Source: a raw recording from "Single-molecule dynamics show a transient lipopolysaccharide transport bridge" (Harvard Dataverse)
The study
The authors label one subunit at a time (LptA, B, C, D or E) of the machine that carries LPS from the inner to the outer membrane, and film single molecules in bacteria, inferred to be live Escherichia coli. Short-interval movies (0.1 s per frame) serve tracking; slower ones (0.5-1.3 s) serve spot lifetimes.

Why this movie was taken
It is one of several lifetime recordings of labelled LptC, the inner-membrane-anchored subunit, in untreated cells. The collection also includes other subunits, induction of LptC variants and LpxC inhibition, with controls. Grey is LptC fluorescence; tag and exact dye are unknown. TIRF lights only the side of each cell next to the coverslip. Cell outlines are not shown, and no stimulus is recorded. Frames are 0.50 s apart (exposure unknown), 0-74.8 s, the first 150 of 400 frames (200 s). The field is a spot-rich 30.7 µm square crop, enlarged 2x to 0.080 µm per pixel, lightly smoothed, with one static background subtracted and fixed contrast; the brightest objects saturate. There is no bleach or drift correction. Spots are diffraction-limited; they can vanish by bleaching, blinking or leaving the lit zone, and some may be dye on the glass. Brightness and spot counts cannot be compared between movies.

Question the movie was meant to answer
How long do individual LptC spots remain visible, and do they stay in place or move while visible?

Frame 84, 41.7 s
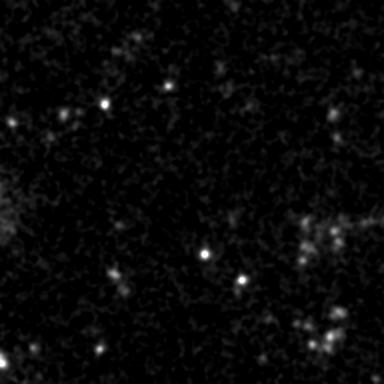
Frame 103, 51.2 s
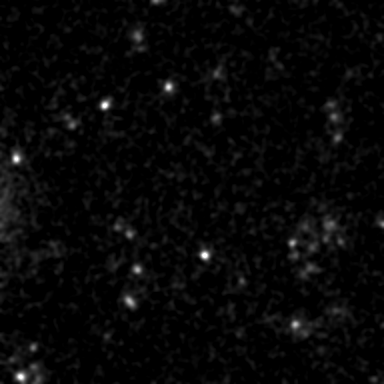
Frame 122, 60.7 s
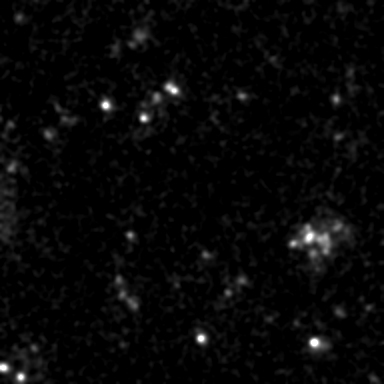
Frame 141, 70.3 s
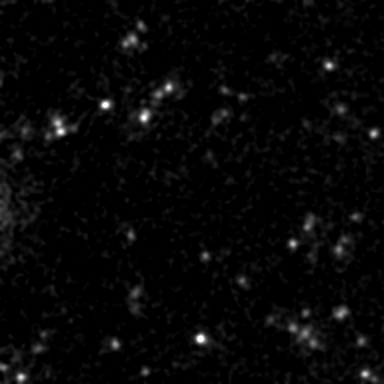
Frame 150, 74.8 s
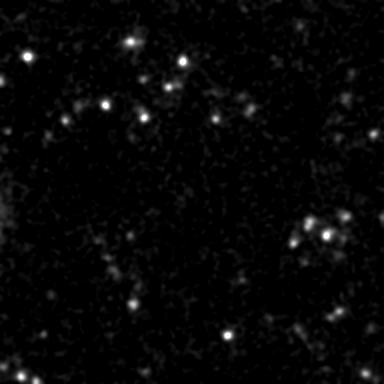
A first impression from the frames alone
A second LptC site stays occupied for about 21 s beside the edge copy, and it accounts for much of the oval. Seen: in every contact-sheet frame from 53.2 to 74.8 s, LptC signal lies within about 0.2-0.3 µm of one site, including the thinned frames (57.2 s) and the surge (60.7 s). The edge copy holds throughout the same period. A looser third site, about 1.7 µm from the edge copy, is occupied in most sampled frames from 60.7 to 72.3 s. The oval at 67.8-68.8 s, which the notes read as a chance arrangement, is therefore built partly on recurring sites. Inference: two or more LptC could be held at once while others diffuse between them, or copies could keep returning to preferred sites. Brightness and shape vary at the new site (elongated at 70.3 and 74.8 s), so visitors or exchange are possible. This does not show a protein ring.

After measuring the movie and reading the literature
A second LptC copy stayed put nearby
In one spot-dense group, 2 spots of the transport protein LptC stayed still about 1.7 micrometres apart for about 20 seconds while others moved past; such still spots are common in these movies, and this place was not in use earlier in the recording.

Three tests the claim needs could not be run: a second label to show bridge engagement, cell outlines to show that both spots share a cell, and an unbound control. The test for preferred, recurring sites came out largely against the claim. What follows concerns one site in one group.

LptC is the membrane-anchored link between the inner-membrane pump and the bridge that carries LPS outward. A copy locked into a bridge should stop moving. Site B behaves like a held spot: localised in 41 of 43 frames 103-145, 1.73 µm from the edge copy, and lit in 41 of 41 frames 105-145 when neighbours are fitted too, where random positions in the group manage at most 37%. After frame 145 the brightest peak lies 0.42 µm away for all five remaining frames. Light remains at B, so the reader's 21 s is plausible, but a hop or replacement is possible. B is also dimmer and less tightly localised than A.

The rest is weaker. The third site is occupied in 33% of frames 122-145; a dimmer place the reader did not name is steadier, 17 of 17 frames 134-150. Repeat places make up 3-4 of the 7-8 spots in each oval frame, about half.

Two independently held copies suffice. This movie has 54 stationary spots of at least 8 s, 20 lasting at least 20 s, and 5 of 5 other movies have such spots. Close pairs sharing at least 20 s number 1, with 1.0 expected by shuffling; for 8 s, 2 against 7.7. B was essentially unused for the first 50 s. Across six movies, same-place repeat dwells first looked commoner than chance, but in 57 of 61 the place had stayed lit, so most are broken tracks; 4 have real dark gaps, none in this movie. A lit gap could hide exchange, so recurring sites elsewhere are not ruled out.

Could processing make it? Per-frame images were measured, so no projection creates B. Static background subtraction cannot create a spot that starts at 52 s, and A shows no drift. Smoothing and enlargement can merge spots within about 0.4 µm, so B may at times be two copies. The crop was chosen for many spots, so crowding is over-represented, and the 150-frame excerpt cuts A off, and B if it persists. Dye on glass is not excluded.

The nearest paper opened, PMC11458178, treats the LptC bridge in vitro; the source could not be opened. Only one described pair is left as new.

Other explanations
1. Repeated return to, or exchange at, a preferred place (about 6%). For: looser scatter, a second spot 0.42 µm away at the end; same-place repeat dwells at first exceed a position-jitter null (6 against 0.58 here; 37 against 4.0, 2 against 0.08, 10 against 1.2, 5 against 1.0, and 1 against 0.17). Against: in 57 of those 61 pairs the place was not dark between dwells, so they are mostly broken tracks of steadily lit spots; 0 of 6 in this movie have a mostly dark gap. Limit: a lit gap could also hide an exchange, and bright-only repeats stay above the null in two movies (21 against 2.3; 3 against 0.45). B itself has no earlier use and no gap.
2. Random crowding by diffusing copies: under 3% for B; likely for most C bouts and much of the oval. Against for B: 41 of 41 frames against at most 37% elsewhere. The Brownian simulation is not decisive: at D of at least 0.05 µm²/s with 3 copies the longest run is 27 frames, but very slow or crowded copies exceed 39.
3. Dye on the glass or a non-functional immobile copy (about 10%). Not excluded; an elongated smear near B in frame 104 is only weakly against.
4. Processing or drift artefact (under 2%): see full report.
5. A protein ring (under 1%): no test supports it.

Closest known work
Nearest in subject: PMC10842706, the source (tried, could not be opened): same data and transient-bridge title. Nearest opened: PMC11458178 (keyword passages) describes LptC linking LptB2FG to LptA in the trans-periplasmic bridge and cites the source as Törk et al. 2023; same machine, but in vitro spectroscopy with no positions in cells. PMC8727689 (keyword passages): bulk biochemistry of complex stability. PMC12738788 and PMC13742822 (short entry): structures. PMC12706146: no match. PMC7918090 and PMC9629720 seen only as search openings: BAM and outer-membrane protein organisation, not LptC. Left as new: only the description of one pair in one group, not a new principle.

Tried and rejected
Earlier reuse of B (0-2%). C as a held site (33%). Excess of close co-dwellers (none in 6 movies). Repeat-site excess: positive at first, then largely traced to broken tracks (57 of 61); 4 of 61 have genuinely dark gaps, 2 in another LptC movie and 2 in LptA. Brownian simulation: depends on assumed mobility. A hand-picked drift spot was misplaced and unused. The first detection threshold of 20 admitted noise (75 detections per frame); statistics used 28 or 6 sd. Nine searches found no in-cell LptC site map.

